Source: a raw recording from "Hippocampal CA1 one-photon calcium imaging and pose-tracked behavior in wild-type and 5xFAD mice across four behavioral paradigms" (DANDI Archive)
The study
A collection of miniscope recordings from dorsal hippocampal CA1 of freely moving mice in three open-field paradigms and a contextual fear task, made for asking how CA1 cells represent place, movement, objects and context across days, genotypes and treatments.

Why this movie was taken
It is one recording of many, not chosen for what it shows. Wild-type female F41, 12 months old, is back in a chamber explored 14 days earlier; 7 days earlier she got a footshock there, then the NMDA-receptor blocker MK-801 (0.3 mg/kg). No shock or injection today. GCaMP6s (AAV, CAG promoter) brightens as calcium rises in active neurons. Left: fluorescence at fixed contrast. Right: local dF/F above each pixel's 30th percentile, diffuse background removed, black 0 to white +22.9%; field-wide changes show only on the left. One-photon imaging through a GRIN lens; 10 raw frames averaged per frame, about 0.34 s apart, 59.43 s, starting 8 s into the session. Pixels 2.5 µm. Rigid motion correction; no bleaching correction. Movement and freezing were scored separately; the mouse is not shown.

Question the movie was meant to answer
Which CA1 cells change in calcium during the memory test, when, and does this relate to movement or freezing?

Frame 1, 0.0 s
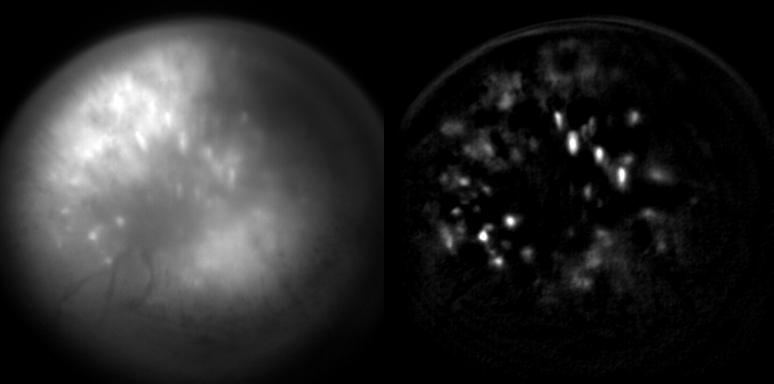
Pyramidal neurons of dorsal CA1, packed in a thin layer beneath the lens, fire sparsely: at any moment only a few are active. Their spikes, often in bursts, open voltage-gated calcium channels, and GCaMP6s binds the calcium that enters, brightening within a few hundred milliseconds and fading over a second or more. In other work, CA1 cells fire at particular places and contexts, and part of the ensemble active during learning is reactivated at recall. Here the mouse is back where she was shocked, and the test is which cells become active and when. MK-801 came after that shock, so it may have disturbed consolidation of the memory rather than today's signalling.

A sparse set of neurons already has raised calcium. About four elongated cell bodies form a loose row along one side of the dim central zone, and several compact, rounder ones lie across it, near the branching blood vessels; most other resolvable cells sit near their own baseline. The softer patches probably mix out-of-focus cells and neuropil. The strong steady glow in the raw view reflects mostly indicator expression, depth and focus, not activity. One frame cannot show whether these transients are rising or decaying, nor whether the mouse is moving or freezing.

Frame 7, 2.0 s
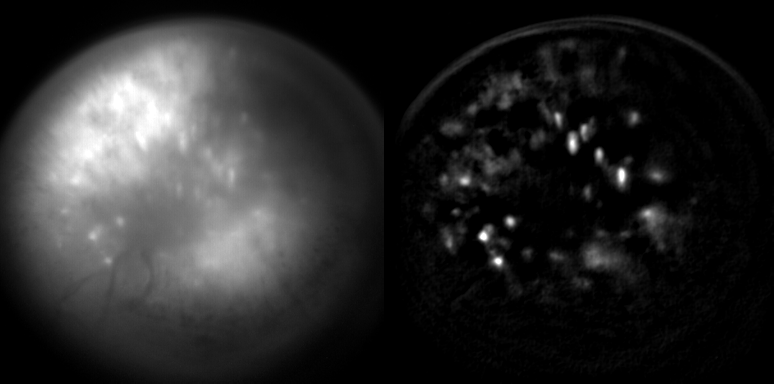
Individual CA1 neurons change calcium on their own schedules, so the active set is shifting rather than switching on together. Beside the large cell in the elongated row, a faint neighbour brightens between about 0.7 and 1.3 s and then dims slightly. A rise this fast fits a short burst of spikes, followed by slower calcium clearance and indicator unbinding. The large cell and the next one along the row fade gradually, as expected if their firing has stopped or slowed. The last cell in the row stays high, so it is probably still firing, or its calcium is clearing slowly. Near the vessels, one compact cell fades while another strengthens.

A soft patch beyond the row peaks near 1 s and subsides. By 2.0 s, broader patches have risen on either side of the dim zone, at the inner margin of the upper expressing region and by the lower one, while the dim zone itself stays flat. The upper region also glows about 3% more in the raw view. This is probably summed activity of neuropil and out-of-focus cells, though a small focus shift could contribute. No link to movement or freezing can be drawn yet.

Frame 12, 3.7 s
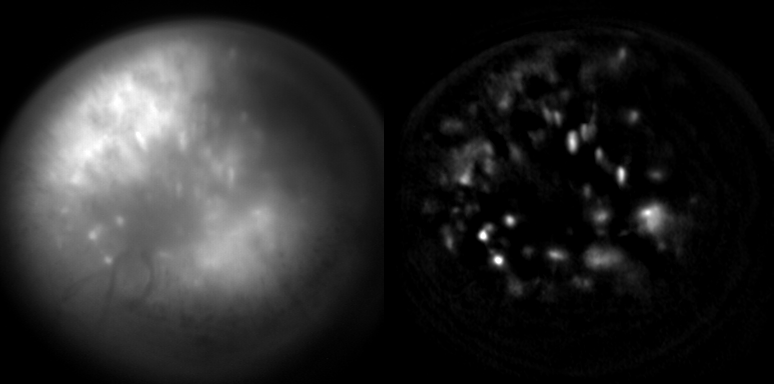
Activity in CA1 is moving to new cells while earlier transients decay. Beyond the elongated row, at the edge of the lower brightly expressing region, a compact source inside a soft halo climbs from 2.0 to about 2.7 s, then stays high. The plateau suggests continued firing, and the halo is probably scattered light plus nearby neuropil or deeper cells. A small cell nearer the vessels rises by 2.4-2.7 s and dims only slightly. Between these two, a blurred source builds slowly from about 2.7 to 3.7 s, more like accumulating calcium from repeated spikes than one brief burst.

In the row, the third cell keeps fading and the last now declines too, so its firing has probably slowed. The compact cells by the vessels change little. Broad patches over the upper expressing region rearrange abruptly at 3.7 s, just as the lens-rim arc disappears; tissue shift therefore probably contributed to the spread seen at 2.0 s.

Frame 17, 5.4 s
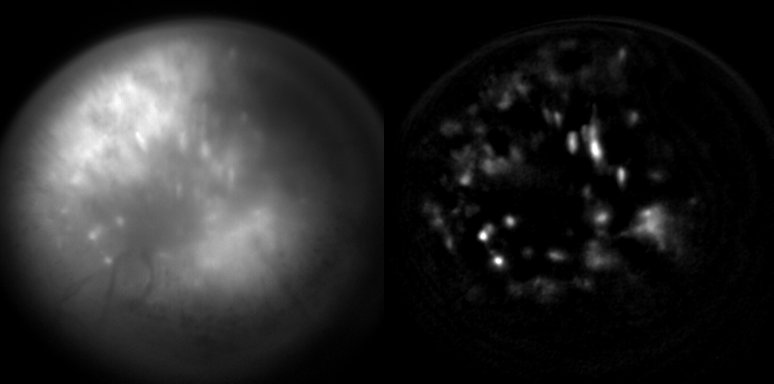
One cell in the elongated row begins a strong new transient while much of the earlier ensemble declines. At the third cell's place, the signal is still weak at 4.7 s, brightens by 5.0 s and becomes the brightest in the row by 5.4 s, a rise that fits a fresh spike burst. Its peak lies slightly nearer the large cell than the old third-cell signal, so this is probably an overlapping neighbour, though renewed firing of the third cell is possible. The signal tapers away from the dim zone, perhaps along a dendrite of the same neuron.

The large and last row cells keep fading slowly. Near the lower expressing region, the compact core loses brightness while its halo persists and a tapering extension toward the dim zone becomes clearer. This suggests the core's firing has eased; the halo may be neuropil, but the returning rim arc means tissue shift could contribute. The slow blurred source keeps brightening to 5.4 s, so its firing probably continues, while the small cell nearer the vessels and a broad patch in the lower region fade. Most compact vessel-side cells stay high.

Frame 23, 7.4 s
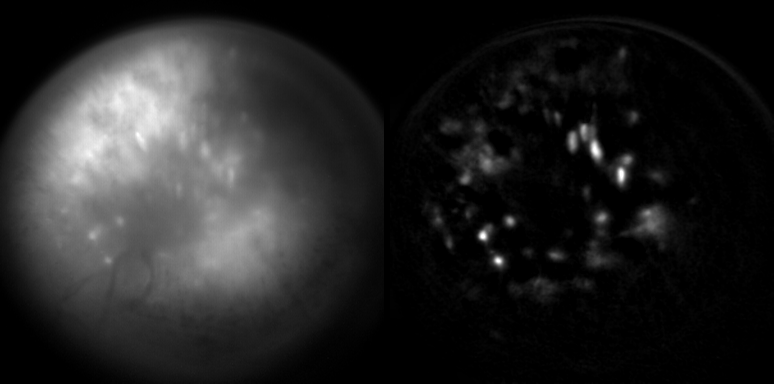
Activity in CA1 is passing between neighbouring cells in the elongated row. The last row cell, which had been declining, brightens again from about 6.4 s and is strong by 6.7-7.1 s, so it has probably fired a new burst on top of calcium not yet cleared. A softer source touching it, on the side away from the dim zone, first appears at 5.7 s, before that burst, and strengthens again from about 6.7 to 7.4 s. Its earlier start and separate peak suggest a distinct neuron rather than a process of the same cell. At 7.4 s a cell between the large cell and the recent burst cell rises sharply, at the same place as the faint neighbour active near 1 s, so probably the same neuron.

The burst cell stays high until about 6.4 s, then fades along with its taper, which fits one neuron clearing calcium. The halo by the lower expressing region also subsides. The last cell's rise persists as the rim arc shifts and returns, so movement is unlikely to explain it; the patchy upper-region changes are less secure.

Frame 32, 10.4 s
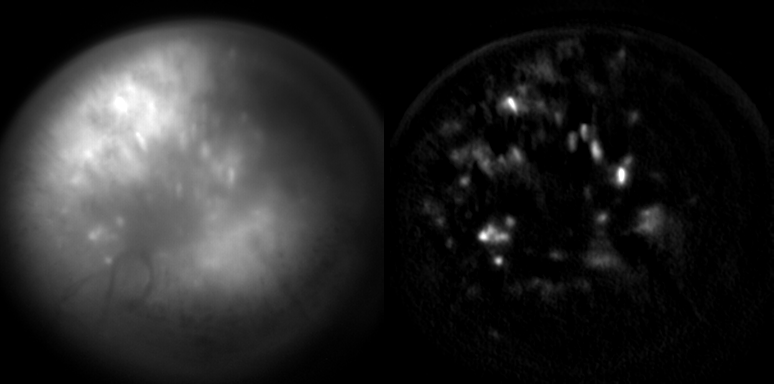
CA1 recruits new cells in two separate places while the mid-row transients decay. In the upper expressing region, a compact source emerges faintly at 8.7 s, is clear by 9.4 s and is strong by 10.1-10.4 s. It also stands out in the raw view, so a neuron there is probably firing repeatedly, its spikes adding calcium faster than it clears. Beside the vessel-side cell, a patch toward the dim zone grows over the same period and resolves a second core by 10.4 s, probably a neighbouring neuron. The other bright vessel cell fades.

In the row, the cell that rose at 7.4 s peaks around 8.1-8.4 s, then declines with the burst cell. The last cell dips by 8.7 s, then climbs to its brightest yet by 10.1 s, which suggests another burst on residual calcium.

The rim arc relocates after 8.7 s and streaky texture appears, so tissue shift makes the diffuse patches uncertain, but it would not easily explain these localized rises.

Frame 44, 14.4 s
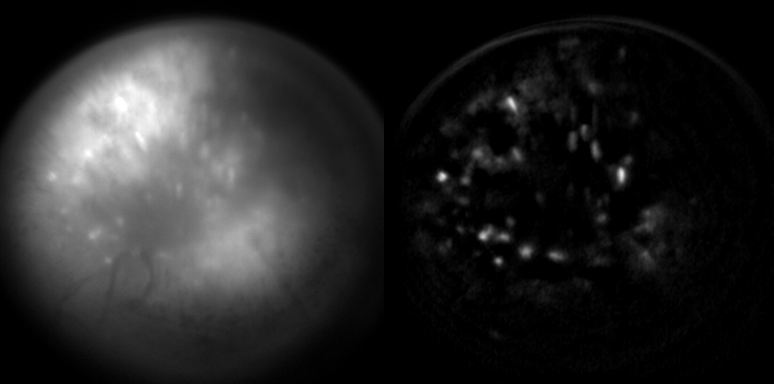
CA1 activity passes to three cells at separate sites while most of the earlier transients run down. Along the dim zone's border with the lower expressing region, an elongated cell, faint until 12.4 s, jumps by 13.1 s and then fades, which fits one short burst. It lies where the small cell nearer the vessels fired at 2.4 s, so probably the same neuron is firing again after about 10 s. A compact cell between it and the vessels is only faint at 13.1 s but keeps brightening to 14.4 s. At the outer flank of the upper expressing region, another cell begins to rise by 12.4 s, rises faster from 13.8 s and is among the brightest by 14.4 s, visible in the raw view too, so it is probably still firing.

The last row cell, its mid-row neighbours, the vessel-side pair and the upper-region cell all dim over several seconds. That is slower than a single GCaMP6s decay, so some sparse firing probably persists.

A thin process beside the mid-row cells and a short chain of weak sources below the last cell appear together at 11.8 s as the rim arc shifts, so tissue movement may have contributed. Scored freezing starts at 13.8 s, after all three cells have begun to rise.

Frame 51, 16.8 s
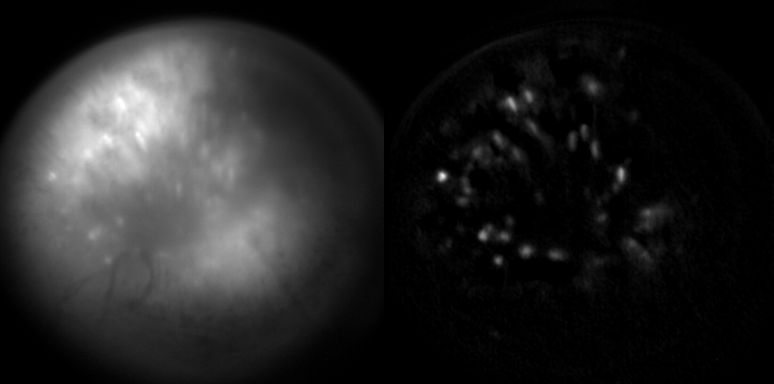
A new group of CA1 sources in and around the upper expressing region becomes active while most of the established ensemble runs down. Between 15.4 and 16.1 s, a compact neuron appears beside the fading upper-region cell, and a soft source farther along the lens edge brightens. The soft source's blur suggests a cell below focus. A third source, nearer the dim zone, is faint at 16.1 s but keeps strengthening to 16.8 s and also brightens in the raw view, so it is probably still firing.

A tapering streak near the new neuron strengthens over the same period and points toward the dim zone. It may be a calcium-filled dendrite, but the rim arc almost vanishes by 16.8 s, so tissue shift could contribute to the streaks. The compact sources were already present before that, making activity the likelier explanation for them.

The outer-flank cell stays high, suggesting continued firing. The last row cell fades steadily, and the compact cell near the vessels has passed its peak.

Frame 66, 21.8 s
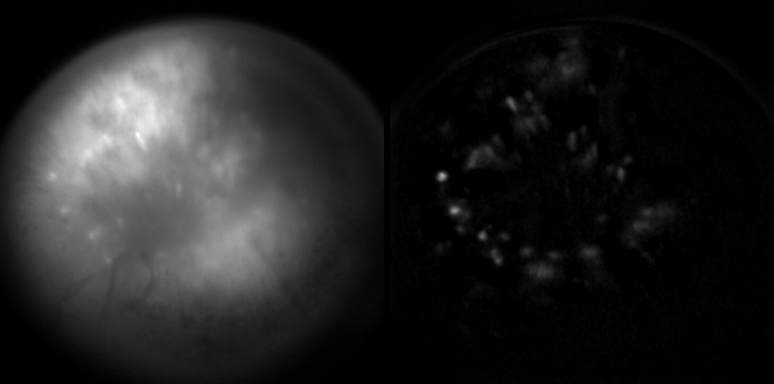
CA1 activity shifts again: two neurons start separate transients while most of the group seen at 16.8 s runs down. Beside the last row cell, on its side away from the dim zone, a compact source is faint at 17.5 s, bright by 18.5 s and then decays, which fits one short burst. It lies where the softer source brightened near 7 s, so it is probably the same cell, and its separate time course supports a distinct neuron. Between the outer-flank cell and the vessels, another cell emerges clearly at 19.5 s, peaks near 20.1 s and eases only a little by 21.8 s. It also stands out in the raw view, so some firing probably continues.

The outer-flank cell stays bright but loses about a third of its calcium signal, so its firing has probably slowed. The last row cell, vessel-side cells and sharp upper-region sources fade.

Broad patches strengthen in the lower expressing region and toward the lens edge by 20.1-20.8 s and partly subside by 21.8 s, probably neuropil and deeper cells. The rim arc is strong from 18.5 to 20.1 s and gone by 20.8 s, so tissue or focus shift may contribute to the patches and the loss of sharp sources.

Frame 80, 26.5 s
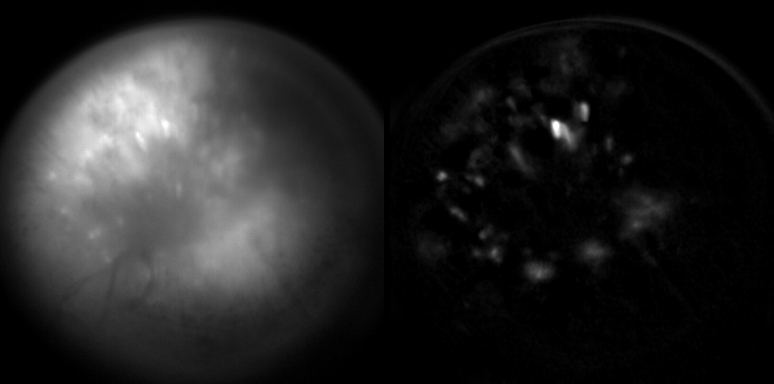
CA1 passes through a quieter stretch, then several neurons become active within about two seconds. Until 24.2 s the row cells and lower-region patches mostly fade, and firing there has probably slowed. The compact neuron beside the last row cell then brightens again, peaking near 24.8 s before decaying. This second separate transient supports its being a distinct cell.

At the upper-region end of the elongated row, a neuron barely detectable at 24.8 s is intense by 25.9 s and stronger still at 26.5 s, standing out in the raw view too. This fits a strong burst with firing still under way. The adjoining tapered signal could be its dendrite or an overlapping neighbour. A separate compact cell joins by 26.5 s on the side away from the dim zone.

The rim arc strengthens again at 25.9-26.5 s, so the new streak at the upper region's inner border and the broader lower-region patches may partly reflect tissue shift. The outer-flank cell and its neighbour toward the vessels dim by the end.

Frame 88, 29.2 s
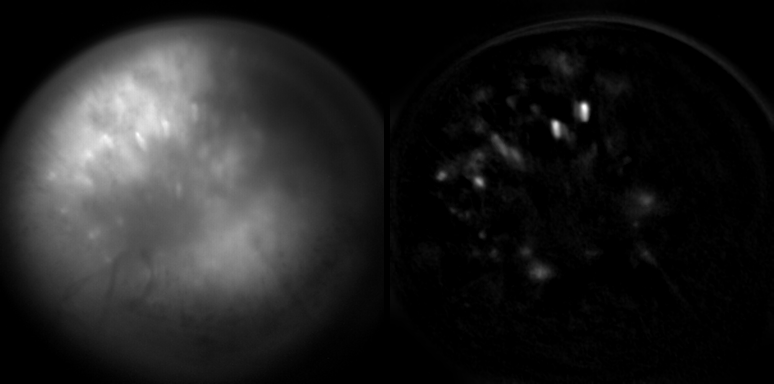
Two neighbouring neurons at the upper-region end of the elongated row now dominate, peaking one after the other. The cell that burst first peaks near 26.5-26.9 s and then declines; the compact cell farther from the dim zone peaks near 27.2-27.5 s and loses roughly a fifth of its signal by 29.2 s. Both bursts have therefore probably ended, with calcium clearing slowly or sparse spikes continuing. The tapered signal beside the first cell fades sooner. That favours an overlapping neighbour over a dendrite of the same cell, though a thin process could also clear calcium faster than its soma. The mouse is scored as freezing throughout, so this pair's high calcium coincides with immobility here.

On the dim-zone side of the outer-flank cell, another compact neuron strengthens by 27.5 s and then decays modestly, which fits a brief burst. The streak at the upper region's inner border gains a second, parallel segment by 27.5 s. These may be two elongated cells or processes, but the rim arc moves at the same time, so tissue shift could contribute.

Vessel-side cells and the lower region's diffuse patches fade, one patch leaving a compact core in a soft halo. Activity has narrowed to fewer cells.

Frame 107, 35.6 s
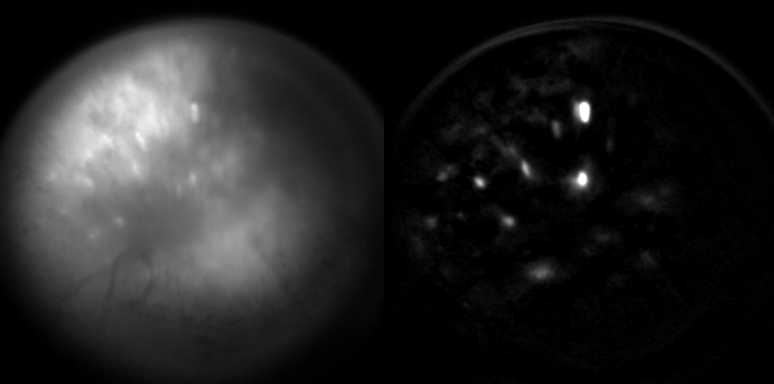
CA1 goes through about four quiet seconds, then several separate neurons become active within about two seconds. Until 33.6 s, both cells at the upper-region end of the row lose calcium slowly, so their firing has probably eased. The one farther from the dim zone then starts to rise at 33.9 s and is brightest at 35.6 s, which fits a new burst on residual calcium. Its neighbour keeps fading, so the two are independently driven.

At the dim zone's border on the row's side, another neuron, undetectable at 33.6 s, appears by 34.2 s and is intense by 35.6 s. Its halo is probably mostly scattered light. An elongated cell at the upper region's inner border follows a similar course, and a compact cell nearer the vessels joins from about 34.9 s. The rim arc shifts at 34.6 s and returns while these cells strengthen, favouring activity over movement of tissue.

The compact neuron beside the outer-flank cell dips near 31 s, then climbs back to about its earlier peak by 34.6 s, so it has probably fired again. The group's onsets follow the end of a 7.6 s freezing bout at 33.2 s, so they could accompany the return to movement, share an input, or coincide by chance.

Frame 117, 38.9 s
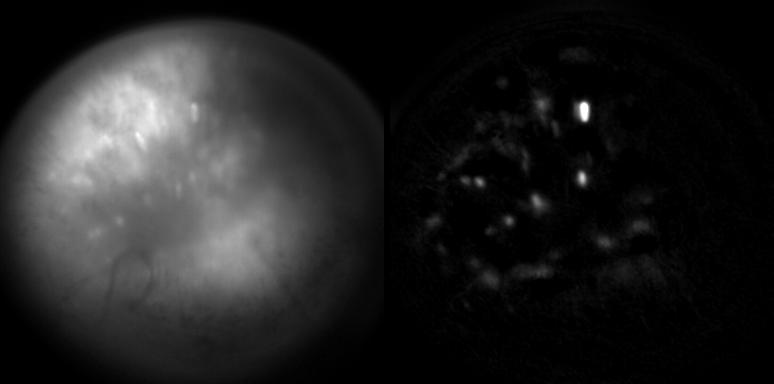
CA1's strongest transients decay at different rates after the cluster at 34.6-35.6 s. The cell at the upper-region end of the row stays the brightest, but its raw signal falls by about a quarter by 38.9 s, so its burst has ended and calcium is clearing slowly or sparse spikes continue; the clipped display hides this decline. The neuron at the dim zone's border loses about half its signal over the same seconds, and its halo shrinks with it, as expected for scattered light. The elongated inner-border cell and the vessel-side cell also decline. Their differing decays make the shared onset look brief, not sustained network drive.

Weaker cells join one at a time. An elongated cell between the two dominant neurons, on their outer side, peaks near 36.3-36.6 s. A soft source beside the upper cell builds until about 37.9 s, and a compact neighbour appears beside the outer-flank pair's persistent cell by 38.3 s.

At 38.9 s a neuron inside the dim zone brightens abruptly, also in the raw view, just after a freezing bout starts at 38.2 s. The rim arc vanishes and the vessels look sharper then, so a focus shift could contribute, especially to the new streaks.

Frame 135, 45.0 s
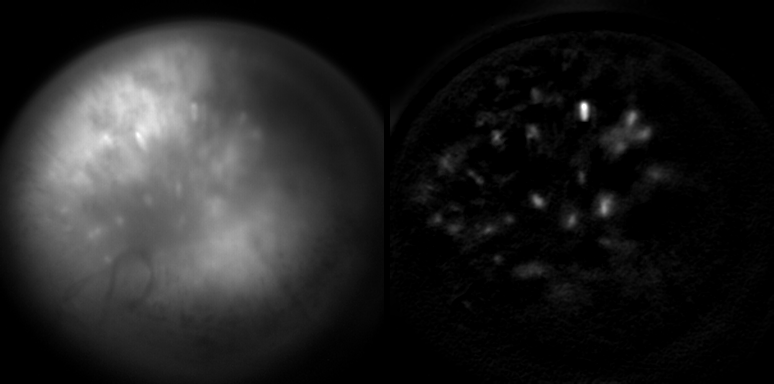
CA1 activity passes from the dim-zone neuron to a new group of cells beyond the row and beside the lower expressing region. The dim-zone neuron keeps climbing to a peak near 40.0 s, then declines over about five seconds. That compact, lasting transient makes firing a better explanation than a focus shift, and its slow decline suggests some spikes continue. The cell at the upper-region end of the row still looks brightest, but its raw signal falls by about 40%, with no new burst, while the dim-zone border cell fades almost away.

By 44.0 s faint sources appear, and by 45.0 s a halo with several cores has formed beyond the row-end cell, away from the upper expressing region, probably overlapping neurons plus neuropil. Two compact cells between the dim zone and the lower region brighten at about the same time, one leading by roughly half a second, suggesting shared input or coincidence. The mouse's scored body motion rises sharply from 44 s, so this recruitment accompanies movement. Streaky texture and a rim shift come with it, so tissue motion may inflate the diffuse glow. A curved strand near the row-end cell at 42.0 s, soon fading, may be a neuronal process.

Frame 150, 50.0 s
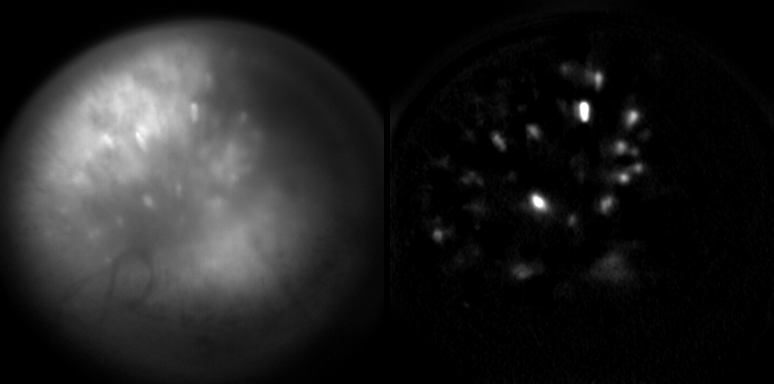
Two established neurons fire new bursts about half a second apart. The dim-zone neuron keeps fading until 46.3 s, then jumps between 46.7 and 47.3 s and stays bright, with a further rise near 50.0 s, so a new burst has probably been followed by continued firing. The row-end cell, which had been losing calcium, more than doubles its raw signal between 47.0 and 48.3 s and then eases, a second burst on residual calcium. Both onsets fall in the two seconds of strongest scored body motion in the clip, which could mean movement or place drives them; one coincidence cannot show it.

Beyond the row-end cell, the diffuse halo peaks near 45.7 s and fades, while its outer compact neuron stays bright and a weaker core persists. Two neurons then join on the side toward the lower region, one by 47.7 s, the other by 49.0 s and brighter at 50.0 s. The two compact cells that brightened near 45.0 s diverge: one fades, while the other dips and recovers by 48.3 s before easing. Such staggered changes suggest individually timed firing.

At 50.0 s another neuron appears beyond the row-end cell, toward the lens edge. Streaks weaken sharply when the rim arc recedes at 48.3 s, supporting tissue shift as their source, whereas the compact transients persist.

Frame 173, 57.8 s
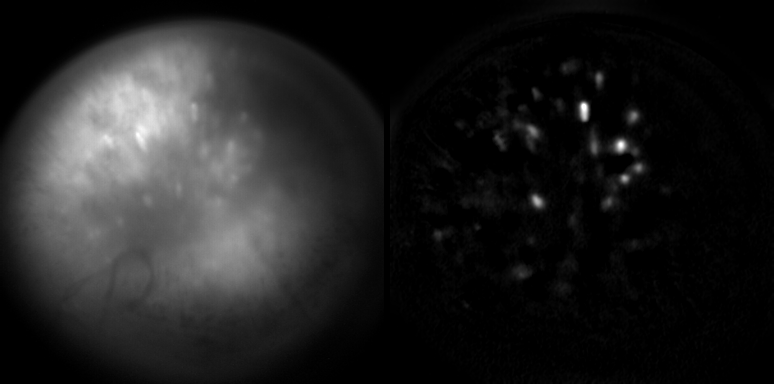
CA1 activity narrows as most cells lose calcium, while one neuron in the cluster beyond the row-end cell fires anew. This neuron, moderate at 51.4 s, jumps from 52.4 s, stays bright to 56.4 s and eases slightly by 57.8 s, so the initial burst was probably followed by continued spiking. Its neighbours hold steady or fade, again suggesting individually timed firing. The dark gap beside it need not mean inhibition, since background subtraction can deepen it between bright cells.

At the upper region's inner border, another cell also brightens from 52.4 s, but it decays sooner; a curved extension visible from 55.1 s may be a process or an overlapping cell. Both rises begin as a scored freezing bout starts at 52.3 s, a single coincidence. The dim-zone neuron declines over about eight seconds with small rebounds, too slowly for one burst clearing, so occasional spikes probably continue. The row-end cell stays near the display ceiling, but its raw signal falls by about a third, so it is clearing calcium slowly rather than firing steadily. At 57.8 s a faint elongated source appears beside it, still unconfirmed as a transient.

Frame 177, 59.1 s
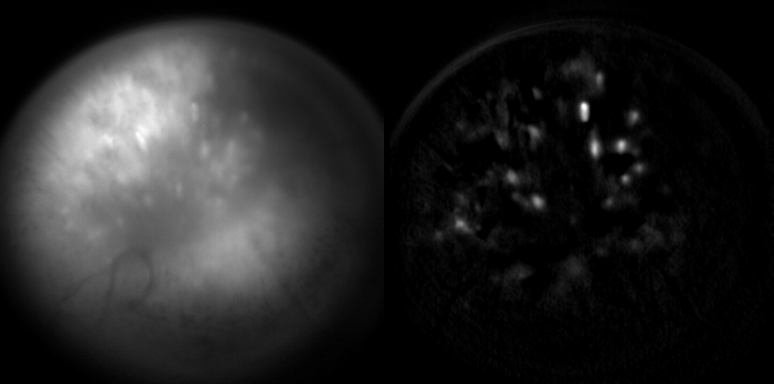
One CA1 neuron fires a new burst while the neighbouring cluster runs down. The faint elongated source beside the row-end cell is now confirmed as a transient: it jumps by 58.1 s, peaks near 58.4 s and eases only slightly by 59.1 s, also standing out in the raw view. The fast rise fits several closely spaced spikes, and the tapering ends may be its proximal dendrites filling with calcium. It lies within about 1 µm of the mid-row cell that burst at 5.4 s, so the same neuron has probably fired again. The cluster neuron that fired at 52.4 s keeps fading, as does the dim-zone neuron, so their spiking has probably slowed.

Two compact sources join by 59.1 s, one between the dim-zone neuron and the upper expressing region, the other on that region's vessel-side flank, where a faint signal precedes the rim arc's return at 58.8 s. Both are probably cells starting to fire, but tissue shift could contribute, and more so to the broad patches. These onsets fall outside any scored freezing bout, the last of which ended at 56.6 s.

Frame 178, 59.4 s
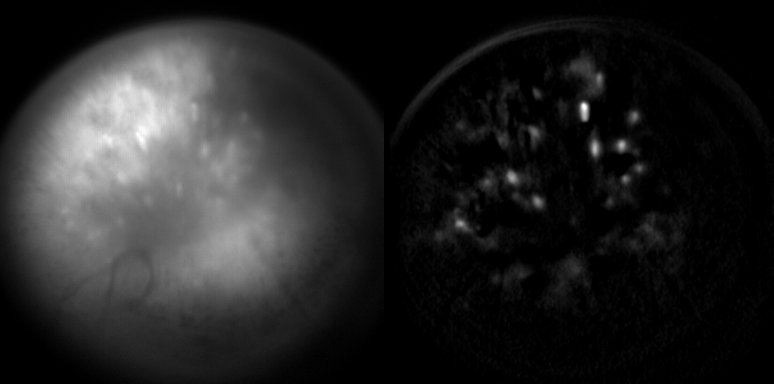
One neuron, the compact cell between the dim-zone neuron and the upper expressing region, continues its calcium rise and is now brighter than the fading dim-zone neuron. The gain is confined to a cell-sized spot while its neighbours dim or hold, so continued spiking is more likely than tissue shift, although its peak and decay fall beyond the recording. A fainter spot beside it, toward the vessels, also strengthens, but one frame cannot establish it as a transient.

The elongated cell beside the row-end cell eases slightly, as expected if its burst has ended. The source on the upper region's vessel-side flank barely changes, so its firing remains unconfirmed. Soft patches gain a little in the lower expressing region and toward the lens edge beyond the row-end cell; they could be neuropil and deeper cells, or tissue shift, since the rim arc also strengthens slightly. The recording therefore ends with CA1 cells still in different phases of activity.

